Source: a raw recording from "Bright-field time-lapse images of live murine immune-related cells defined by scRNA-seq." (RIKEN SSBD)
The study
The depositors filmed single live mouse cells without labels, then isolated them with an automated cell picker and profiled them by single-cell RNA sequencing, which gave each cell its type. One set covers three cell lines (T cell, leukemia, hematopoietic progenitor), apparently imaged as a mixture (inferred from the file name); another covers primary blood CD4+ T, CD8+ T and B cells.

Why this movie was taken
It is one of many recordings in a collection pairing live-cell images with sequencing-defined types; it was not chosen for a particular event. This cell was assigned to the leukemia line. No treatment, stimulus or control is recorded; medium, temperature and substrate are unknown. Greyscale bright field, one focal plane, 20x objective, Nikon Ti2-E; brightness is optical contrast that depends on focus, not a reporter. 30 frames, 1 min apart, 0 to 29 min. The field is a 32 x 32 µm crop, enlarged 4x to 0.08 µm per pixel, with fixed contrast and no frames dropped or averaged. The crop appears to be re-centred on the cell in each frame (inferred), so travel across the dish cannot be measured.

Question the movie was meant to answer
No specific question is stated; what do the cell's outline, shape and internal texture look like over 29 min, and do they change?

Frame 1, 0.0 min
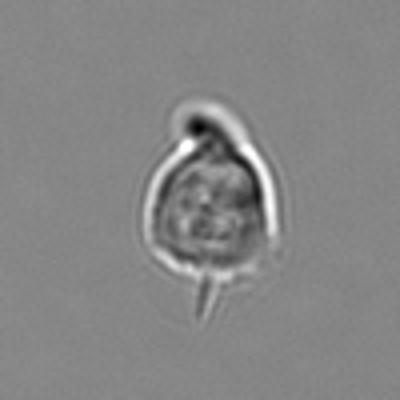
This is a single mouse leukemia-line cell, its type assigned by later sequencing. In such blast-like cells a large nucleus usually fills most of the body, leaving a thin rim of cytoplasm. Beneath the membrane, a cortex of actin and myosin II sets the shape: even tension rounds the cell up, while local actin polymerisation or cortical weakening pushes out protrusions, and contraction draws them back. With no treatment recorded, the movie simply asks how steady this outline and interior are over half an hour.

The cell is already polarised rather than a resting sphere. Its body, about 10 µm wide, tapers at one end into a short neck with a bent, dense tip, which could be a uropod-like tail, a blunt pseudopod or a bleb. From the opposite, broader end a straight, thin spike extends about 4 µm, either a filopodium or a retraction fibre still stuck to the substrate. Direction of travel, if any, cannot be read from one frame. Beside the spike the margin is fainter and slightly ruffled, so the membrane there is probably thinner and spreading. The mottled interior fits nuclear texture overlapped by organelles, though unlabelled contrast cannot separate them. The continuous, mostly sharp boundary and lack of fragmentation suggest an intact, probably living cell.

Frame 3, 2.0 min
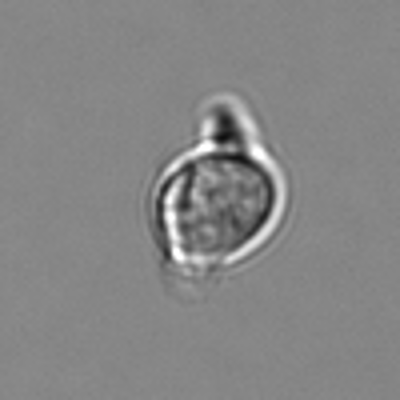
The cell is cycling quickly between extension and contraction along a stable axis, which now looks like a migrating cell's front and rear. By 1 min the body has stretched from about 14 to 19 µm (without the spike) and narrowed, and the broad end has pushed out a thin, uneven sheet, with a faint arc beyond it that may be its outermost edge. By 2 min the body is short and round again, and a smaller sheet remains, shifted to the other side of that end. Branched actin growth probably drives the sheet, and actomyosin contraction the rounding.

The dense tip persists and straightens, favouring a uropod over a transient bleb. The spike is gone within a minute, retracted or overrun by the sheet. Its place at the protruding end favours a filopodium, though a retraction fibre is not excluded. The new sharp line along one flank is probably a membrane fold or ruffle lying over the body. Forward travel remains unmeasurable in this re-centred crop.

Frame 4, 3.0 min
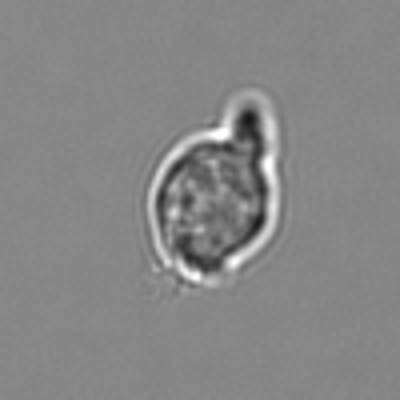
The cell has largely drawn in its leading sheet and filled out behind it. By 3 min only a ragged fringe remains at one corner of the front. The body has lengthened from about 8.5 to 10.5 µm and narrowed slightly, so the strong rounding seen at 2 min is already relaxing. Loss of the sheet probably means that branched actin growth slowed there while filaments were dismantled or pulled inward, though the body may instead have flowed forward over its base.

The sharp line along the flank has disappeared, and mottled cytoplasm now reaches the outer edge there. This fits a temporary fold or thin flap that smoothed out as the body filled it, although a small change in focus could contribute.

The dense tail persists but now sits off-centre, its outer side running continuously into the opposite flank. That supports a lasting uropod-like structure. The front–rear axis has tilted, through bending or whole-cell rotation, without polarity being lost.

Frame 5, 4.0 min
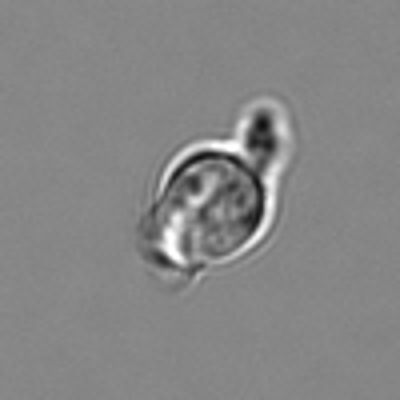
The cell is protruding at its front again while the body behind rounds up. At the corner where only a ragged fringe remained, a thin, ruffled sheet now reaches roughly 2–3 µm past the body, probably driven by renewed branched actin growth. The fringe may have been its starting point. A strong bright band with a dark rim at its base fits a fold or a step from thick body to thin sheet, though tilt out of the focal plane could exaggerate it.

The body has shortened from about 10.5 to 9 µm, with a smooth, dark edge around its rear and flanks. Cortical actomyosin contraction there could push cytoplasm into both ends, but this is a guess.

The tail persists as a lobed, dense knob on a paler neck, and the body's edge now curves across the neck's base. This suggests tightening there, with no sign that the knob has detached. Discrete dark spots inside are probably organelles or nucleoli, shifted or brought into focus.

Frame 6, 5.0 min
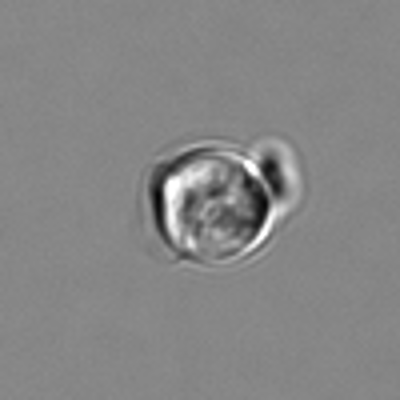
The cell loses its extended profile at both ends, leaving a nearly round body about 9–9.5 µm across, probably because it tips or lifts partly out of its former plane. Its projected area falls by about 15% in this minute, and the bright halo that surrounded it has nearly gone from most of the margin, which contraction in the plane of the dish would not by itself explain. A change in focus could remove the halo too. At the front, the thin ruffled sheet has given way to a narrow thick rim along the margin, with only a small point left at one corner. The protrusion begun at 4 min was brief, either withdrawn or folded over the body.

The tail changes more: its knob now reaches only about 2 µm beyond the body instead of about 5 µm, and lies against it as a compact, dense lobe. Tilting would foreshorten it in this way, although myosin-driven shortening of the neck remains possible. The body's edge runs unbroken between body and lobe, so their connection is no longer visible, but separation is not shown.

The tail has shifted about 33° around the body and the front rim the same way, favouring whole-cell rotation with polarity retained. The rearranged internal texture fits rotation too.

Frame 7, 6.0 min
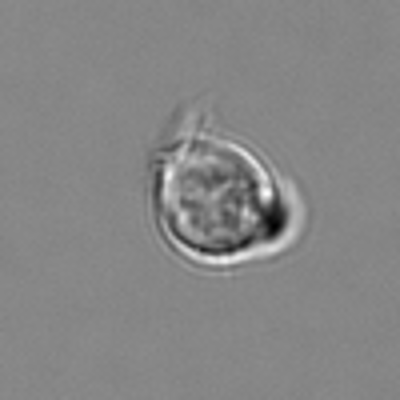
The cell is protruding at its front again, this time from one corner. A thin, streaked sheet reaches about 3 µm past the body, with a short pointed projection beside it. Narrow ridges cross the body's edge at the sheet's base, which fits a folded ruffle or filopodia-like bundles within it. The thick rim along the front has thinned meanwhile, so its membrane and actin may have fed the new sheet, although fresh branched actin growth is equally possible.

The tail has broadened at its base and now merges with the body. One flank runs smoothly into the lobe, and the edge that divided them at 5 min is interrupted. This supports a tail that stayed attached and is being drawn in, although overlap in projection could look similar.

Front and tail have both shifted about 45–50° around the body in the same direction, again favouring whole-cell rotation with polarity kept. Such easy turning suggests weak or very local adhesion. The body itself remains nearly round.

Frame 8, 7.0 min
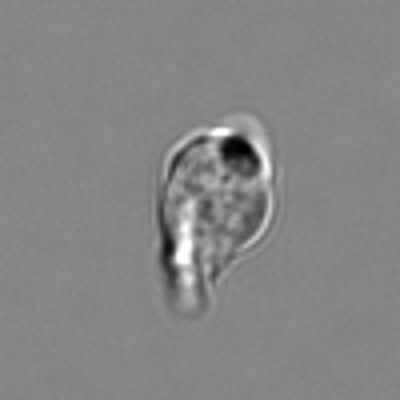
The cell has broken out of its rounded state and stretched again, from a body about 9.5 µm across to roughly 15 µm end to end and 8.5 µm wide. The streaked sheet of 6 min is gone. A blunt, finger-like lobe 3–4 µm wide now extends from the end opposite the dense tail, beside a short tapered corner. Branched actin growth, or cytoplasm squeezed forward by cortical contraction, could drive it. A bright ridge running from mid-body into the lobe fits a thick fold or rolled ruffle, partly out of focus, rather than a flat sheet.

The tail probably persists as the dense, round lobe about 3 µm across, still with a pale cap outside it. It now lies almost entirely within the cell's outline, either drawn in further or overlapping the body. It has swung some 85° around the body within a minute, back against the turn of the preceding minutes and almost undoing it. The cell is therefore swivelling to and fro rather than rotating steadily, as a loosely held body might. The front's position differs by more than the tail's, so it was probably rebuilt opposite the tail, not merely carried round, straightening the axis.

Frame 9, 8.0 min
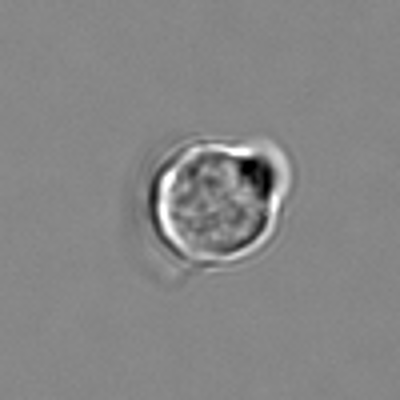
The cell has rounded up again, pulling in the finger-like front lobe and its tapered corner within a minute. The outline has gone from about 15–16 µm long to a nearly circular body about 10 µm across, with a smooth, sharply defined margin nearly all round. Actomyosin contraction of the whole cortex, with actin disassembly in the lobe, probably drove this. The bright ridge has vanished too, as expected if it was a fold belonging to that protrusion.

A very faint fringe remains 1–2 µm outside the body opposite the tail, with a small blurred tip. It could be the remnant of the lobe or a new thin sheet lying out of focus.

The tail persists through the collapse: its dense part is now an irregular patch, about 2.5 µm across, against the margin, under a pale cap bulging about 1 µm outward. The tail has shifted only about 20–25° around the body, so this minute's axis is largely kept. Polarity thus seems to outlast each individual protrusion: the rear persists as a structure while the front is remade, even though its direction has been swinging.

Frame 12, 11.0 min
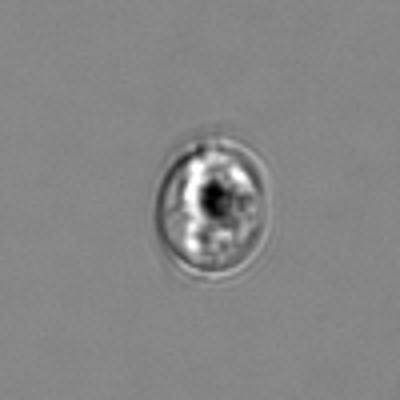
The cell has gone through another protrusion cycle, then abruptly lost its front-to-rear profile. The faint fringe left at 8 min spread by 9 min into a broad, thin sheet reaching 2–3 µm beyond the body, which favours new growth over a mere remnant, probably by branched actin. By 10 min it had shrunk into a ragged margin with a small rounded knob, perhaps a ruffle or bleb. Through this the tail stayed roughly opposite the front as a dense lobe under its pale cap.

By 11 min the cell is a smooth oval, about 9 by 11 µm, with no protrusion beyond its outline. The dense patch has moved within a minute from the margin to near the centre, beside a bright internal ridge. The cell probably tipped so that the tail overlaps the body, with the ridge marking a folded front. Full retraction with internal rearrangement, or a focus change, could contribute. Polarity is hidden here, not shown to be lost.

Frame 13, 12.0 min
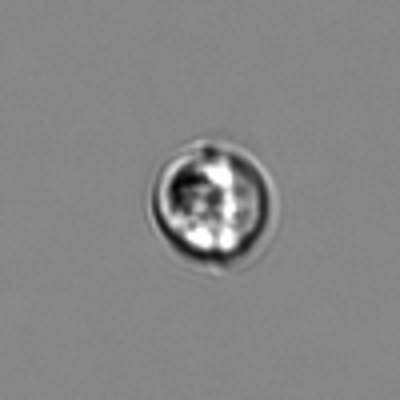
The cell appears rounder still and its interior has turned over, most likely because the body is rolling through an end-on position. The oval of about 9 by 11 µm is now a nearly circular profile about 9.5–10 µm across, with no sheet or tail beyond it and a projected area nearly 10% smaller again. An elongated cell standing on end would look like this, although even cortical tension could also round it. The bright outer halo is replaced by a dark rim, which fits steeper sides or a body sitting at another height, or a shift in focus.

The dense patch has moved about 2.5 µm from the centre to one flank, becoming a crescent. That continues the direction of its move a minute earlier, so it has now crossed to the side opposite the tail's last clear position at 10 min. The bright ridge lies on the patch's other side; opposite shifts like these are expected if the two lie at different heights in a rolling cell. A small dark spot stays near the same pole, which argues against a half-turn in the plane of the dish. Rebuilding of the ridge and patch remains possible.

A slight point has appeared at the opposite pole, perhaps a small fold or a beginning protrusion. The dense tail can no longer be identified securely.

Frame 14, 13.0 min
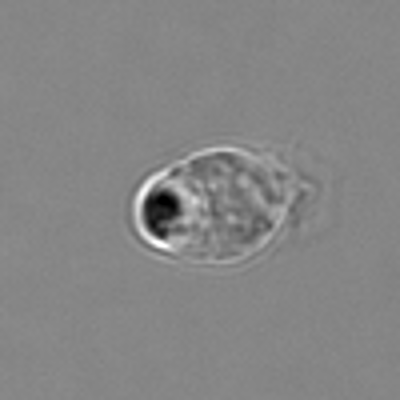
The cell comes out of its round phase with its front–rear axis turned nearly end for end. A dense lobe sits at the narrower end of a tapering body about 12.5 µm long and 9 µm wide, and a faint, ragged sheet reaches 2–3 µm past the opposite end. The lobe now points about 150° away from the tail's last clear position at 10 min. It lies on the same side as the 12 min crescent, and the dense patch had crossed the body from the old tail side. The simplest reading is therefore that the cell tipped over its own end, carrying a persistent tail across to the other side, so polarity was probably hidden at 11–12 min rather than lost. A tail newly built at the other end is not excluded, since one-minute frames do not show the crossing continuously.

The body now lies flatter along the dish: its projected area has grown by about a quarter and the thick dark rim and bright internal ridge are gone, although a focus change may contribute. Active stretching could also explain some of the lengthening, with branched actin probably driving the new sheet.

A slight waist beside the lobe fits a broadened neck. The small point at 12 min did not become the front, which formed roughly a quarter-turn away, so that point was more likely a passing fold.

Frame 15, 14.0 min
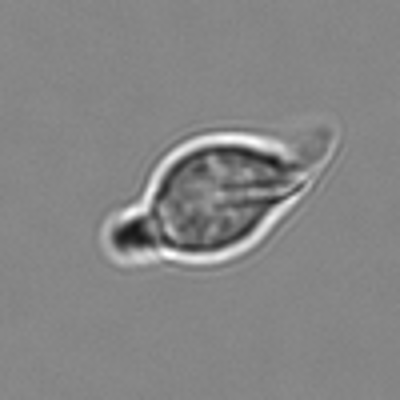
The cell reaches out at both ends along its existing axis, to roughly 20 µm tip to tip from about 15–16 µm a minute earlier, while its body settles flat. The projected area grows by more than a third and a bright halo returns around the whole margin, as expected of a cell now lying along the dish in a steadier plane, although a focus change would restore the halo too. Part of the lengthening may therefore be the cell lying down rather than active extension.

The dense lobe that lay inside the tapered outline now stands out as a tail about 4 µm long, with a sharp constriction at its base. This supports its identification as the persistent tail. It may simply be seen in profile now; a tightened actomyosin ring at the neck could also have squeezed it out, or the body may have contracted forward away from it. The body's edge crosses the neck as a thin line, but separation is not shown.

At the front, the ragged sheet has given way to a thin, smoother flap reaching 4–5 µm from the body, probably driven by branched actin. One edge continues directly from the flank. Lengthwise ridges run from its base to mid-body, fitting folds under tension or actin bundles. The axis has tilted only about 20–25°, with polarity retained.

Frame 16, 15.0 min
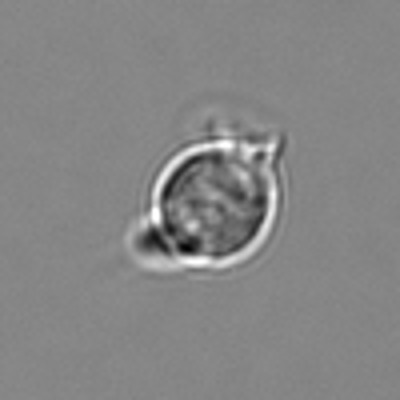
The cell has contracted from both ends, reversing most of the 14 min extension: tip-to-tip length falls from roughly 20 to 15 µm and the body becomes a nearly round profile about 10 µm across. Cortical actomyosin tension probably drove this once the front flap lost support. The lengthwise ridges vanished with the flap, which favours tension folds over long-lived actin bundles.

The front was partly rebuilt rather than simply lost. A short point, about 2 µm, remains near the old flap, while a very faint fringe, probably a thin or out-of-focus sheet, spreads along the neighbouring margin. The tail shifted only about 10° around the body, so this sideways move of the front is more likely renewed local actin growth than whole-cell rotation.

The tail shortened from about 4 to 3 µm but persists. A new dense patch lies just inside the body's edge beside it, perhaps tail material drawn inward, the tail base overlapping the body, or organelles gathered there. The thin dividing edge remains, but the 14 min constriction clearly did not progress to visible separation.

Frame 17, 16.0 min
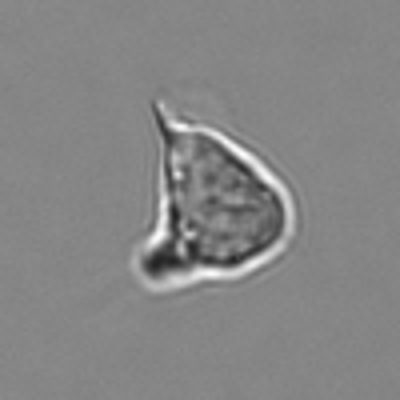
The cell has broken out of its round shape again, but asymmetrically. One flank, bulging at 15 min, is now drawn nearly straight for about 9 µm between the tail and a new spike about 2 µm long, while the opposite side stays rounded. Such a taut, slightly concave edge suggests cortical tension between two held points. The spike could therefore be a retraction fibre stuck to the substrate, although a filopodium is equally possible and adhesion is not shown.

The old front point is gone. The spike rises roughly 80° away from it, whereas the tail has moved only about 10°, so the front was again remodelled locally rather than carried round. A very faint fringe persists beside the spike, which now lies about 100° from the tail, bending the axis.

The tail's neck has widened, and dense material now runs from lobe into body across an interrupted dividing edge. This strengthens the case that the tail stayed connected. The paler, more evenly mottled interior fits a flatter body, though focus may contribute.

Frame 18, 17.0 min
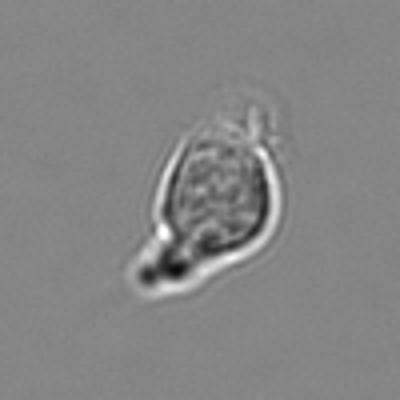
The cell has straightened its front–rear axis: the taut, bent shape of 16 min relaxes into a tapering body about 9 µm wide, with a front now nearly opposite the tail. The spike has gone and the once straight flank bows outward. That fits release of a held point, making a retraction fibre somewhat more plausible, although a withdrawn filopodium would look similar.

The faint fringe beside the former spike has become a thin, ruffled sheet with two short ridges, reaching roughly 2–3 µm past the body, with a fainter arc beyond. Branched actin growth probably expanded the fringe, with the ridges as folds or filament bundles. The body's sharp edge fades at its base, as expected where thick cytoplasm thins into a sheet.

The tail has moved less than about 10° around the body, so the front again realigned to a stable rear. Its dense material now appears as two dark spots, perhaps gathered organelles or folds, and one flank tapers smoothly into it, supporting continued attachment.

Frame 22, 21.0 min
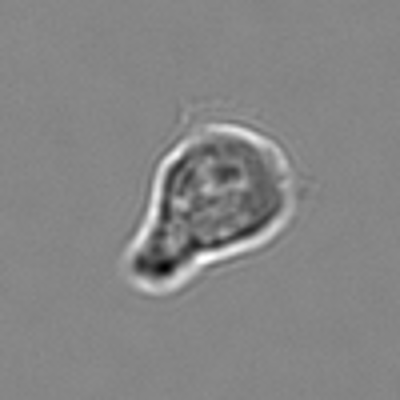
The cell has completed another extension–collapse cycle around a nearly fixed rear. By 18 min the ruffled front had become a narrow, folded lobe and the cell a spindle about 21–22 µm long. A minute later the body was round, about 10 µm across. A ridge running from mid-body into a thin projection 3–4 µm long fits the lobe folding or rolling up as the cortex contracted, although a new filament bundle is possible. That projection was gone by 20 min, leaving a blunt bulge nearby. The front is now broad, with faint fringes beyond two parts of it, probably thin new actin-driven sheets.

The neck narrowed to a waist during the rounding, then reopened; mottled cytoplasm now runs into it, giving a pear-shaped cell. This suggests reversible cortical tightening rather than progress toward shedding the tail. The tail's two dark spots persist throughout, making organelles or other lasting contents more likely than passing folds, and its position has barely shifted.

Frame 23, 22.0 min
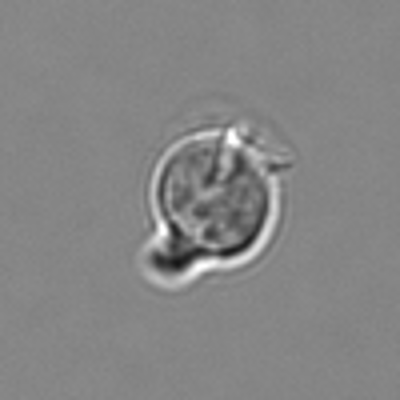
The cell has rounded up again, most likely through whole-cortex actomyosin tension. The pear shape has become a nearly circular body about 10 µm across, with a sharp waist at the tail. Cytoplasm that occupied the wide neck was probably squeezed into the body. The tail still reaches about 3 µm beyond it and has barely shifted around the body, so again the rear outlasts the change in shape.

At the front, a crumpled flap with a short spike has appeared, and a V-shaped ridge runs from its corner about 4 µm into the body. As at 19 min, such a ridge accompanies rounding, which supports slack membrane folding as the cortex contracts; a nuclear cleft is possible. A faint arc beyond the neighbouring margin may be a thin sheet.

A thin line again crosses the tail's base, with dense material outside it. It could be the nuclear edge rather than a dividing membrane. The tail's two dark spots have blurred into one band, perhaps by crowding or focus.

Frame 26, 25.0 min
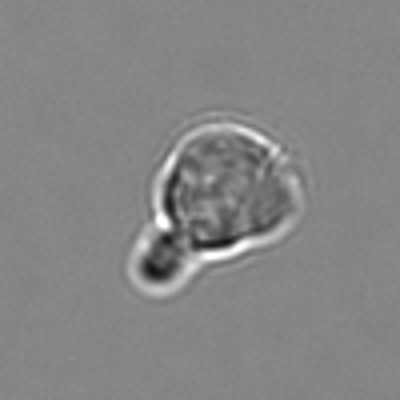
The cell runs through another squeeze–relax–squeeze cycle at its neck while the rear stays put. By 23 min the crumpled flap has shrunk to a small knob, and the V-shaped ridge has gone with it, favouring a membrane fold over a nuclear cleft. The tail meanwhile draws in to a short, broad stump. By 24 min it extends again through a wide neck, making the cell pear-shaped, and at 25 min the neck narrows to a waist behind a finger-like tail 4–5 µm long. Local actomyosin tightening probably drives this.

At 24 min a mottled disc is set off from the front margin by a paler rim, with granular material between the disc and tail. The disc is probably the nucleus, so the line across the tail's base is more likely its edge than a dividing membrane. The tail's two dark spots return, fitting organelles gathered behind the nucleus, as in other leukocytes' uropods.

At 25 min a blunt, smoother bulge widens the front beside a small notch, perhaps a new pseudopod or bleb.

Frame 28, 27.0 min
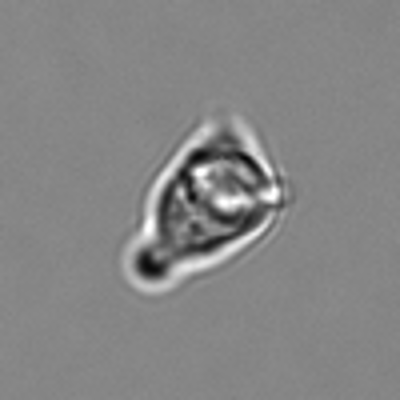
The cell first relaxes its neck, then splits its front into two competing-looking corners while the tail stays put. By 26 min the waist has opened into a pear shape, and the blunt bulge of 25 min has gone, leaving a small spike and ruffled fringe. By 27 min the body is nearly triangular. A tapering lobe extends about 2–3 µm on one side, its tip fading as if thin or out of focus, and a short thick knob forms roughly 80° around the margin. Local actin growth probably drives the lobe.

Strong ridges now run from the knob into the body and curve around an oval about 6 µm across. As earlier knobs had similar ridges, front membrane folding over the body is the likeliest explanation. A squeezed or lifted nucleus beneath could contribute, as could focus.

The tail keeps one dense tip, while granular cytoplasm fills the region between it and the oval. The tail's second dark spot may have moved forward into this open neck, though it cannot be followed with certainty.

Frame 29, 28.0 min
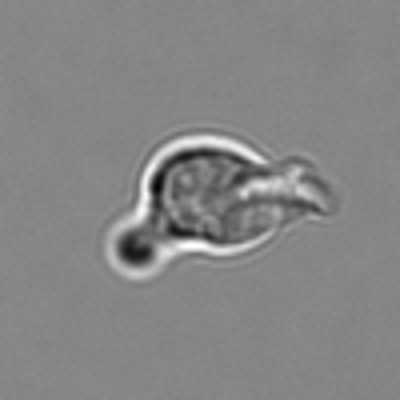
The cell resolves its two-cornered front in favour of one side, withdrawing the tapering lobe within a minute while the short knob gives way to a folded flap reaching about 4–5 µm past the body. The flap lies in nearly the knob's direction and the tail has moved only about 15°, so local remodelling explains this better than whole-cell rotation. Branched actin growth probably extended the flap, while cortical actomyosin smoothed the abandoned corner into a round flank; shared membrane or actin could have passed between them, but this is a guess.

A ridge about 7 µm long runs from mid-body into the flap, whereas the ridges around the 27 min oval are gone. Their rapid loss favours surface folding over a lasting nuclear deformation.

The neck has narrowed again behind a dense, rounded tail. A mottled disc, probably the nucleus, now lies close to it, and the granular cytoplasm that separated them has mostly been displaced or hidden. The second dark spot cannot be identified securely.

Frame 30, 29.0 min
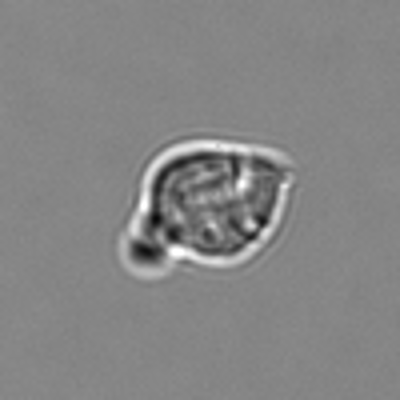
The cell ends the movie by collapsing its front again: the folded flap of 28 min has been withdrawn or absorbed within a minute, leaving a blunt, wedge-shaped front with one small point. Tip-to-tip length falls from about 19 to 16 µm, while the body fills out slightly to roughly 12 by 10 µm. Cortical actomyosin tension, with actin disassembly in the flap, probably drove this, although cytoplasm may also have flowed forward into its base.

The long ridge has gone with the flap, again favouring membrane folding. Two short ridges near opposite flanks of the front are probably leftover creases. Dense spots now lie just inside the tail's base, perhaps organelles or folds, while the tail has shortened by about 1 µm but remains joined to the body.

Over 29 min, the outline and internal texture thus changed almost every minute, with fronts repeatedly rebuilt around a longer-lived, uropod-like rear. No division or tail shedding is seen, and net migration remains unmeasurable.

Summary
This leukemia-line cell behaves like a polarised, amoeboid leukocyte: a short-lived front is repeatedly built and withdrawn opposite a longer-lived, dense, uropod-like tail. Branched actin growth probably drives the thin sheets and lobes, and cortical actomyosin tension probably rounds the body and tightens the neck; neither was labelled.

The tail was present at 0 min and turned slowly, by about 40° in 4 min, while sheets came and went. From 5 to 13 min the cell was probably tipped or partly lifted: its projected area was 85–117 µm², against 122–154 µm² otherwise, and its bright outer halo was weak or inverted. In that phase the tail swung to and fro by 20–85° per minute, reversing at 7 and 10 min. It overlapped the body at 11–12 min, then reappeared at 13 min about 150° from its 10 min position, so the cell probably tipped end over end. From 14 min it lay flat again, and the tail stayed within about 35° while the front was remodelled locally: extension to about 20 µm at 14 min, collapse at 15 min, a spindle at 18 min, rounding at 19 and 22 min, two corners at 27 min, and a flap at 28 min withdrawn by 29 min. The neck narrowed and reopened repeatedly, without visible tail shedding.

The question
The movie answers clearly for outline and shape: both change almost every minute. The cell alternates between a nearly round body about 10 µm across (8, 12, 15, 22 min) and tapered, pear or spindle forms up to about 22 µm long (14, 18, 21 min). The round outline at 12 min, and perhaps at 8 min, owes something to viewing angle. A dense tail recurs throughout (0, 6, 13, 21, 29 min), except when it cannot be identified securely at 11–12 min.

Internal texture is answered only partly. The interior is mottled, with dark spots, transient ridges and, at 24 and 28 min, a probable nuclear disc. It changes too, but one focal plane cannot separate organelle movement from folding, rolling or focus. Net migration, and so true front and rear, remains unmeasured.

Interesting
1. The tail's swings and its reversal fall in the same minutes as the shrunken outline and lost halo, and all end together at 13–14 min. The cell may have stood up on a small contact, swivelled, toppled over and settled. Another leukemia-line cell in this collection (plate8_31) shows the same sequence, with its tail end-on and then on the opposite side. Focus drift alone cannot turn the axis. Which part holds the dish is a guess; uropods of effector T cells are often detached on ICAM-1 (PMC8058417), so the front or body may be the anchor. Uncropped z-stacks with interference reflection microscopy, on adhesive and non-adhesive surfaces, would test it.

2. The tail outlasts many fronts, and its neck tightens and reopens with dark spots often inside. This could be a stable uropod gated by local myosin, with organelles behind the nucleus, as for the microtubule-organising centre in T cells (PMC2808253) and lysosomes in dendritic cells (PMC8184920). I am moderately confident of the persistence, less of the identity. Live myosin, nuclear and organelle labels, with ROCK or myosin inhibition, would test it.

3. Ridges often appear with narrow lobes or flaps, or as the cell rounds, and vanish within a minute or two. They may be excess membrane folding under changing tension, a reserve for the next protrusion; neutrophils use much finer surface wrinkles in this way (PMC5575107). Confidence is moderate, because nuclear folds or focus could mimic them. Fast three-dimensional imaging of membrane and nuclear labels with a tension probe would distinguish these.

